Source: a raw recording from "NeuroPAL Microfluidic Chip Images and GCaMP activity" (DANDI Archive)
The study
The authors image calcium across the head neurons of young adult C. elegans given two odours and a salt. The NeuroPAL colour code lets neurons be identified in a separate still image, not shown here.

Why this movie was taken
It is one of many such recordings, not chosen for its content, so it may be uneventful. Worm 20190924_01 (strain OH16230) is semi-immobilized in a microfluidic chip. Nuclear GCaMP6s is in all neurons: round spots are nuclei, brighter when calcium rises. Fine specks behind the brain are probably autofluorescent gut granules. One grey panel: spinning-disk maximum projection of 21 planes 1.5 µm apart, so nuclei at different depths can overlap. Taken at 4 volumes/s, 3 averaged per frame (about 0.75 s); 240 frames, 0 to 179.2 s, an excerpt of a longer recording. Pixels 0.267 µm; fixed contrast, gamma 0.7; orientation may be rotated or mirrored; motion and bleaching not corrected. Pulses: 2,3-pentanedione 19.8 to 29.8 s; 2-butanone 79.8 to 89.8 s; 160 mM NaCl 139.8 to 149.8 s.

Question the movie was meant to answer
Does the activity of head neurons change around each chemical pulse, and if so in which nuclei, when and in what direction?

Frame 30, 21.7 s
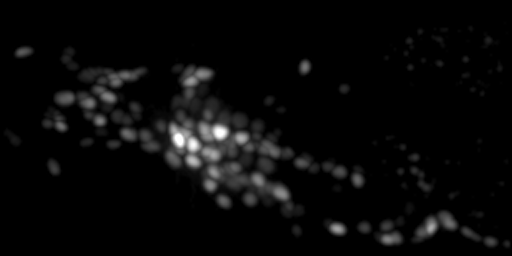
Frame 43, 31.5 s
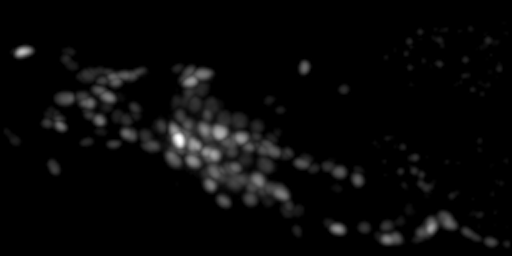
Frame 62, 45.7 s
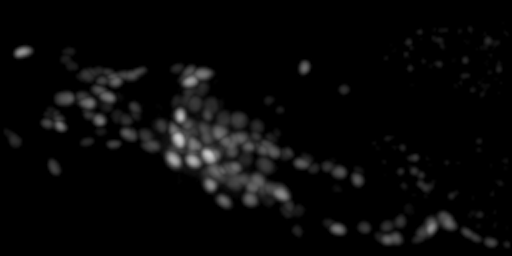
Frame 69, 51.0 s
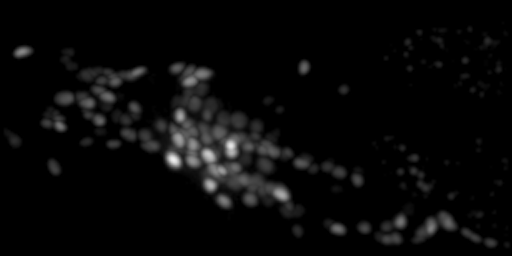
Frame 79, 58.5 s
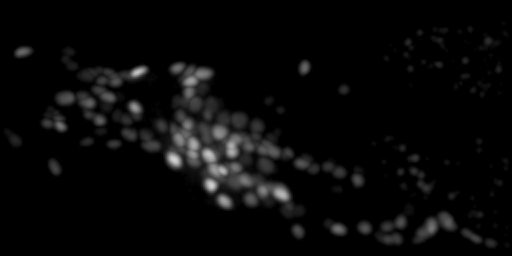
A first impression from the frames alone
One nuclear position is excited by both odours and suppressed by salt, then rebounds after salt, next to a salt-ON neighbour. Seen: the nucleus jumps at pentanedione onset (near saturation by 21.7 s) and falls after removal. It jumps again, less strongly, with butanone (81 to about 94 s). It dims during salt and exceeds its starting level by 155.2 s, while its neighbour does the opposite. Established: ASEL responds to salt increases and ASER to decreases. Inference: this could be an ASER-like salt-OFF cell that is also driven by odour, directly or through synapses. A duller option is that the odour solutions had slightly less salt than the buffer, so an OFF cell would fire throughout the pulse. Two cells overlapping in depth could also produce it.

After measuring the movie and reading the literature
One worm nucleus: odours raise it, salt quiets it
In one worm, a single head-neuron position brightened during two smells, dimmed during salt and rebounded when the salt was removed, while the nucleus beside it brightened for salt; the cell was not identified, weaker versions turn up at other positions and in some other worms, and a salt-sensing cell class is already known to respond to a closely related smell.

What could not be tested comes first: the cell has no name, no depth information and one pulse per chemical, there is no salt-matched or buffer-only pulse, and the strongest form of the claim did not repeat beside a salt-ON cell in any of five other worms.

What is seen: in worm 20190924_01 one nucleus in the middle of the head cluster brightens about fourfold during 2,3-pentanedione (a lower bound, as about 16% of its pixels are clipped) and about twofold during 2-butanone, falls by 40% during salt, and rebounds above its pre-salt level afterwards. The nucleus touching it brightens in salt, 31 to 69, and shows no clear odour response. All four responses lie outside the first nucleus's off-pulse fluctuations. The observation is confirmed in 1 of 1 worms.

Could the projection produce it? Yes, if two nuclei overlap in depth. Odour maps, a spontaneous rise and the resting nucleus coincide (r 0.99-1.00), while the salt rebound sits 2 pixels to the left and correlates less well. The nucleus had mostly moved there before salt, and a neighbour moved the same way. The resting nucleus nearly disappears in salt. One cell is simpler; two are not excluded. Averaging three volumes and excerpting cannot create sign changes locked to the pulses.

Is it salt in disguise? The odour responses exceed the rebound from 160 mM salt, and a second salt-OFF nucleus falls during butanone. Against that, the salt-ON neighbour does rise after pentanedione ends. The idea is weakened, not excluded.

Which cell? Opposite salt signs in adjacent nuclei suggest ASEL and ASER (PMC8429449), and ASE is known to be activated by diacetyl, a close relative of pentanedione (PMC6894930). A search run on review counts against a unique ASER: three positions in this worm, and two in each of 535, 544 and 554, have the same four signs, with none in 547 and 549. Pseudo-timings rarely produced any, so the response type seems real, but several cells or a left-right pair may carry it. In 554 and 549 a strong central nucleus is excited by salt as well as by odour.

Verdict: a real response of unknown cell, ASER being the leading single candidate at about 40%, another chemosensory or downstream neuron almost as likely. Odour excitation of ASE is known; what would be new is odour exciting ASER while sparing ASEL, and the evidence for that is one worm. The source paper could not be read and may already plot it.

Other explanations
1. Another amphid neuron, or a first-layer interneuron downstream of several, about 38%. For: several positions share the signs; another nucleus, E at 200,152, is salt-OFF. Against: A's amplitude is far above the others and it touches a cell of exactly opposite salt sign.
2. Two nuclei overlapping in depth, about 15%. For: maximum projection; 2-pixel (0.5 µm) offset and lower correlation of the salt maps (0.76-0.82); NMF split A into a main and a smaller component. Against: most of the offset preceded salt and a neighbour drifted too; the resting nucleus that matches the odour map at r 0.99 itself nearly vanishes in salt.
3. Odour solutions lower in salt than the buffer, about 5%. For: B drifts slightly down in the odours and rises from 21 to 36 about 2-7 s after pentanedione ends. Against: no prompt rise after butanone (22 to 25 in 6 s); E falls in butanone and rises on removal; A's odour peaks (about 130 and 94) exceed its rebound from 160 mM salt (about 54). All in checks.
4. Flow or pressure switch, about 2%. For: buffer switches give weak sensory responses in another study (PMC13661047). Against: opposite signs for different pulses; no buffer-only pulse exists here to test it.
5. Motion, bleaching or clipping, below 1%: cannot give these sign changes.

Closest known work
PMC6894930 (opened), the nearest: ASE activated by 10 s diacetyl pulses, abolished in unc-18, kept in odr-10; AWC and ASK inhibited. Same: a salt cell class excited during an attractive diketone pulse of the same length. Differs: diacetyl rather than pentanedione or butanone; the passages read do not separate ASEL from ASER or pair odour with salt in one cell. Left as new: that pairing, if A is ASER.
PMC4577979 (opened): both ASE neurons respond to benzaldehyde, secondarily through neuropeptides. Differs: at odour removal, the opposite sign.
PMC8429449 (opened): ASEL responds to salt increase and ASER to decrease; its own naive worms showed no ASER response after 3 s of salt. Odour not covered in the passages read.
PMC13661047 (opened): ON and OFF sensory clusters, weak buffer-to-buffer responses.
PMC6333676 and PMC10503759 (abstracts only, not opened): opposite ASEL and ASER salt coding; ASEL responds to glucose decrease.

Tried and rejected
Two-cell overlap from the 2-pixel offset: mostly explained by drift present before salt, not excluded.
NMF of the patch: not clean enough to prove one cell.
Salt mismatch, tested through B and E: not favoured.
First conjunction search was cut off in print; repeated with shifted-time controls for all six movies. It raised the number of worms with same-sign positions to 4 of 6 and showed that A is not the only one, which counts against a unique ASER.
My first draft said only single pixels neared saturation; a check shows about 16% clipped in pentanedione.
544 (305,187), a salt-OFF candidate beside the salt-ON cell: no rise to pentanedione; it does not reproduce A, and tracking there is doubtful.
A guessed paper id opened an unrelated article.

